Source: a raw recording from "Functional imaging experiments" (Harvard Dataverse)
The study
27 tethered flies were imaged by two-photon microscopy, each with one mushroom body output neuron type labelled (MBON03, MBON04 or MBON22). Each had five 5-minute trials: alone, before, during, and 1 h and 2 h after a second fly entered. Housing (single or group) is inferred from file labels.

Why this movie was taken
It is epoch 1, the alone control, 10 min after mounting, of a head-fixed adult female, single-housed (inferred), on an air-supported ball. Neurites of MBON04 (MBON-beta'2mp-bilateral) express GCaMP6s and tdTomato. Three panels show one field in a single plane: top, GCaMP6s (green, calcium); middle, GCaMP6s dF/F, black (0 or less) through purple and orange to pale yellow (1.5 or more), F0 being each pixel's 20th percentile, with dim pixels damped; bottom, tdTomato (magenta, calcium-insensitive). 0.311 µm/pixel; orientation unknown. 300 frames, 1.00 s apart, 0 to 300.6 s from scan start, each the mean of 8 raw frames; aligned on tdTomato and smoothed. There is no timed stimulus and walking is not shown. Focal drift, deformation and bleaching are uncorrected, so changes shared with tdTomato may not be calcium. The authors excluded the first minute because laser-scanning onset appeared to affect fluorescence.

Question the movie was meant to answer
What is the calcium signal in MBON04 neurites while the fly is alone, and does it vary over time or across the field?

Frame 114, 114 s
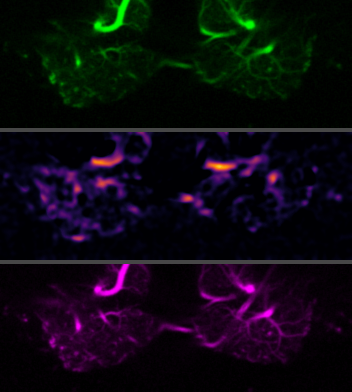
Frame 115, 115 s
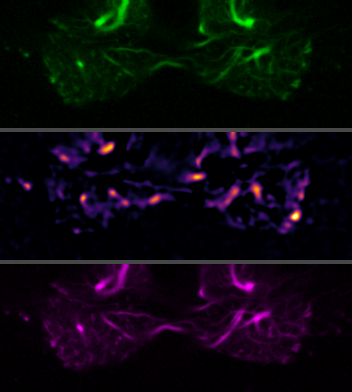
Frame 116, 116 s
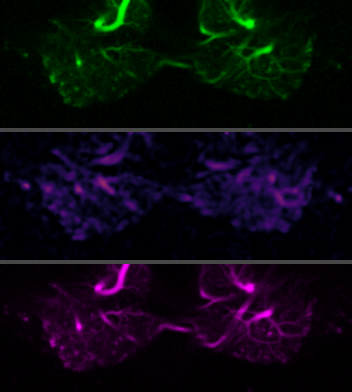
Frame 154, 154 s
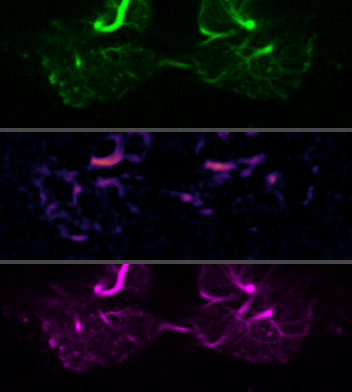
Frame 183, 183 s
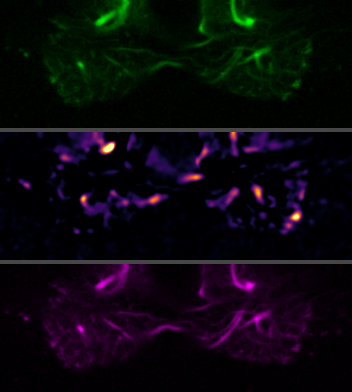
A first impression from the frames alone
Large depth displacements recur about every 30 s, and each opens a calcium event except one 'missed beat' at 149 s. Frames and earlier notes: strong, abrupt displacements occur at about 86-87, 115, 149, 183, 212, 241 and 273 s, giving intervals of about 28, 34, 34, 29, 29 and 32 s. Diffuse calcium follows all of them but the one at 149 s, which sits midway through the 116-183 s gap between events. The long quiet period may therefore be one cycle in which the movement occurred and MBON04 did not respond. The notes report the coincidence between movement and calcium but not this spacing. Inference: a slow internal or motor cycle (gut or crop contraction, abdominal movement, grooming or walking bouts, arousal) may gate MBON04 in a fly given no stimulus. Caveats: few cycles, displacements picked out by eye, and extra displacements at 67, 158, 170, 180, 245, 265 and 283-287 s that do not fit.

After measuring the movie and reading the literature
Brain shifts sometimes bring calcium, without a beat
In one five-minute recording of one fly, sudden shifts of the brain coincide with calcium rises in a pair of memory-centre output neurons more often than chance, but the shifts keep no demonstrable 30-second beat and the single 'missed beat' is not unique.

First, what could not be tested: whether the fly walked, groomed or contracted its gut at each shift, whether shift or calcium came first, and whether any other fly does this. Everything here is one fly in five trials.

MBON04 is a bilateral output neuron of the mushroom body. In the 'alone' trial its two neurite fans brighten and fade together (r=0.92), and the brain now and then jumps out of plane. The first reader saw jumps about every 30 s, each opening a calcium event except one, at 149 s.

The jumps are real: 7 of 7 are found by a tdTomato index at 28-34 s spacing, and 6 of 7 precede a higher GCaMP/tdTomato ratio. Some of that is optical. When similar planes are compared, the rise nearly vanishes at 115 and 241 but stays at 87, 183, 212 and 273. After the first minute, jumps are followed by calcium onsets above chance in this trial (7/15, p=0.005) and pooled (24/65, p=0.008), but in none of the other four trials alone at p<0.05.

The rhythm does not hold up. Jumps at 264 and 282 s are larger than two of the chosen seven but were left out. Excursions as a whole have a spacing CV of 0.66, and autocorrelation near 30 s is within what an AR(1) process gives (p=0.17-0.71). The train looks improbable only when the 30 s window is taken from these same events (p<0.001 at one threshold; CV p=0.03); with periods scanned p is 0.06-0.42. Zero of four later trials repeats it.

Nor is 149 s unique. The larger jump at 264 s also brings little calcium. The 282 s jump does not count, because calcium was already high. Across trials, 25 of 43 large jumps from low calcium bring no rise, 11 of 15 in 1h, where the same displaced plane recurs over mostly dark fans. A jump is therefore not sufficient for calcium. Whether it is necessary is open: in 'alone' all 8 onsets after 60 s have a displacement within 4 s.

The likeliest cause, inferred, is that movement or arousal shifts the brain and, in some behaviours, raises MBON04 calcium. Nearest known is brain-wide activation by walking but only ventral activation by grooming (PMC10168698). The treadmill record named in the dataset could decide it. The source paper was not found. What remains is an ordinary, partly optical coincidence of movement and calcium in one fly; the 30 s cycle and its single missed beat are not supported.

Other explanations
(1) A slow internal or motor cycle gating MBON04: about 5%. For: even spacing of the seven; weak 29-33 s autocorrelation peaks. Against: p=0.06-0.42 once periods are scanned; 0 of 4 later trials. Not run: other flies, raw frames, treadmill.
(2) Calcium rises mainly a focal artefact: about 15%. For: tdTomato components plus time explain R2 0.23-0.59 of the ratio, displacement correlates with ratio at -0.07 to -0.50, and plane matching removes the rise at 115 and 241. Against: it leaves +0.06 to +0.22 at 87, 183, 212 and 273; the residual correlates 0.78-0.92 with the ratio; the same shifts without rises in 1h.
(3) The displacement at 149 differs in kind (another behaviour): not separable from (4). Its vector is nearly all PC1, but so is that of 87, which is followed by calcium. It is also the smallest step of the seven.
(4) MBON04 failed to respond to an identical movement: cannot be tested without behaviour.

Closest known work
Nearest: PMC10168698 (opened by keyword passages): whole-brain activity rises with spontaneous walking in tethered flies, less consistently with flailing; grooming activates only ventral regions. Same: movement-linked spontaneous activity, and some movements without it dorsally. Differs: behaviour measured; not MBON04; no 30 s cycle in passages read.
PMC10076225 (opened by keyword passages): ascending neurons carry behavioural state to the brain; notes behaviour-induced motion artefacts. Differs: neck-connective axons.
PMC4416108 (opened by keyword passages): odour responses of M4/6 MBONs; little movement. Differs: not the bilateral MBON04, no spontaneous activity in passages read.
PMC7582864 (opened, keyword search only, no match): mushroom body and social attraction.
Left as new: nothing established; the coincidence in one fly is of a known kind.

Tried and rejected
Withdrawn from my first draft: calcium rises 'without displacement' at 23 and about 219 s. Tdtomato excursions lie at 27 and 217, frame 23 is in the minute the authors excluded, and with a 3-MAD threshold no 'alone' onset after 60 s is displacement-free. Over all trials 5 of 45 onsets are free (during 224; 2h 145, 191, 239, 288), with a permissive definition. Also withdrawn: 282 as a clean failure, and 'coincidence in three of five trials', which needs the first minute and a favourable threshold.
Period scan is weakly powered for short jittered trains; it gave one nominal 22.5 s chain in 2h (p=0.023-0.45), with 2h autocorrelations p=0.053 at 45 s (step) and 0.08 at 23 s (ratio); not corrected for many tests, treated as noise. 'Before' ratio peaks at 60-66 s (p=0.32).
Positive control: the indices recover the seven visible displacements and visible calcium events.
Could processing produce it? The seven were picked by eye from still frames, which can create an even train. One-second means and smoothing blur order; rigid alignment cannot fix depth; PC1 is only a proxy for depth. dF/F uses a fixed baseline and shows plane changes as hot spots. Gamma was inverted approximately, saturated pixels excluded. No frame-to-frame difference was zero, so no exact duplicate frames in sequence.

